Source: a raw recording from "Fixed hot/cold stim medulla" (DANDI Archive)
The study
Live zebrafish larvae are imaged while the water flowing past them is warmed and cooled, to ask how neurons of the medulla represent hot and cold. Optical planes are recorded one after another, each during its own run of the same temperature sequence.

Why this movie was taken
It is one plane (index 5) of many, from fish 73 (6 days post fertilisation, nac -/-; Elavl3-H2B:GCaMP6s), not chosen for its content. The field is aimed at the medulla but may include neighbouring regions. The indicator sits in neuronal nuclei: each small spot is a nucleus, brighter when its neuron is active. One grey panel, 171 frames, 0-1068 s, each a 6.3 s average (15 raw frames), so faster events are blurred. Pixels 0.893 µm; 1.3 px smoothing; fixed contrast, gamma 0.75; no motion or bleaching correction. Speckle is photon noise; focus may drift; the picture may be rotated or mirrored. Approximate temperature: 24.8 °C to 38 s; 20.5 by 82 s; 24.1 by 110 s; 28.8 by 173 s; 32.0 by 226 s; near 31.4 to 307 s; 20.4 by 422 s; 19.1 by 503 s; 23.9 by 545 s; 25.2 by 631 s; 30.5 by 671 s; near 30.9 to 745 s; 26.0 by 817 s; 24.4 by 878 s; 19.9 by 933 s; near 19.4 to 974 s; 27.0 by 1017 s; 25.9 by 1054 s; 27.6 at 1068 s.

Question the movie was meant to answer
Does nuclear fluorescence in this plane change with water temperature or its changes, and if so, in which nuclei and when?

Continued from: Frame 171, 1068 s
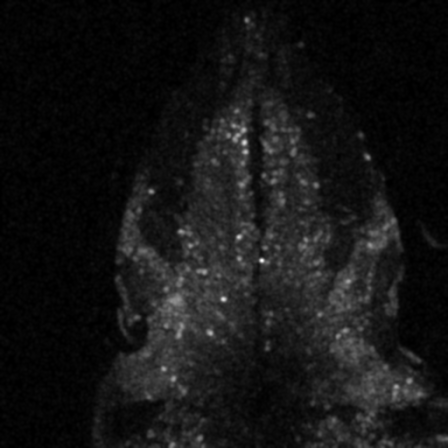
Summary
In other larval studies, some hindbrain neurons compute the rate of heating and others are excited by cold (PMC10310322); here nuclear calcium reports which hindbrain neurons recently fired. Four patterns emerged.

- Cooling: Neurons were recruited gradually at about 44-82, 358-427 and 880-936 s, in the midline row, lateral bands and a file toward the cerebellum. During cold holds much of this faded, whereas a cluster straddling the midline persisted (about 427-515 and 924-980 s, with members also bright at 75-88 s) and was lost early in each rewarming, near 22 °C.
- Bursts: Both neuropil-border clusters and one or both columns lit up together, then dimmed within seconds. Twelve such events came in water above about 28.5 °C (176, 207-220, 232, 251, 270, 295, 320, 660, 691, 722, 741-748 and 766 s). Bursts also came at 6-13, 540 and 597 s at mild temperatures, and probably at 911 and 930-936 s during cooling, so heat makes them likelier without being required. Swimming or struggling could drive them, but tail movement was not recorded.
- Sustained heat: A few nuclei stayed bright through both hot periods while bursts came and went. The clearest, toward the cerebellum, was bright at about 210-370 and 666-790 s and dim otherwise.
- Midline row: These neurons fired during cooling and cold, but also in hot water (226, 704 s) and at mild temperatures (119-138, 616-635 s), so they do not simply report temperature.

The tissue changed depth between 0 and 6 s, and it moved by about 4 µm across the image in step with temperature. Calcium-poor outlines also match best at similar temperatures, so a small temperature-linked focus change probably affects which nuclei appear.

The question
Yes, with limits. About 87 of 481 measured nuclei were brighter in all three cold episodes than in mild or hot water, and the same three rises appear in two other planes of this fish and in two other larvae. The border clusters change little in steady cold, so the rise is not a uniform effect of temperature on the indicator. Fading in held cold (427-484, 942-967 s) with steady outlines suggests cooling-rate sensitivity or adaptation; the midline-straddling cluster is the best candidate for following cold level, although one of its members also fires in heat. About 17 nuclei were brighter in both hot holds than in any mild or cold period, the best candidates for following heat. Bursts cluster in heat but fall at other times in a neighbouring plane of this fish, and the last rewarming (980-1018 s) triggered none. Temperature-linked focus drift remains the main caution; motion-corrected volumes and repeated cycles are needed to settle single nuclei.

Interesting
1. The midline row is strong soon after hot bursts (226 and 704 s). This could be rebound from inhibition, or return to the same resting depth. Confidence is low to moderate. Volumetric imaging with a calcium-independent nuclear label and tail tracking would separate these; silencing inhibitory neurons would test rebound.

2. The midline-straddling cluster outlasts rapid cooling, then falls soon after rewarming begins, by about 101, 528 and 993 s. Its neurons may integrate cold and be reset by warming. Confidence is moderate for the pattern, low for the mechanism. Cold steps of different lengths and depths, with rewarming at different rates, would test it.

3. Bursts differ in which neurons join. Those at 176, 251, 660 and 691 s share most nuclei and favour the column opposite the midline row, whereas 295 and 320 s share another set with more of the row's own column. They could be turns to opposite sides, or different depths. Confidence is low. Tail recording with faster volumetric imaging would test whether side predicts turn direction.

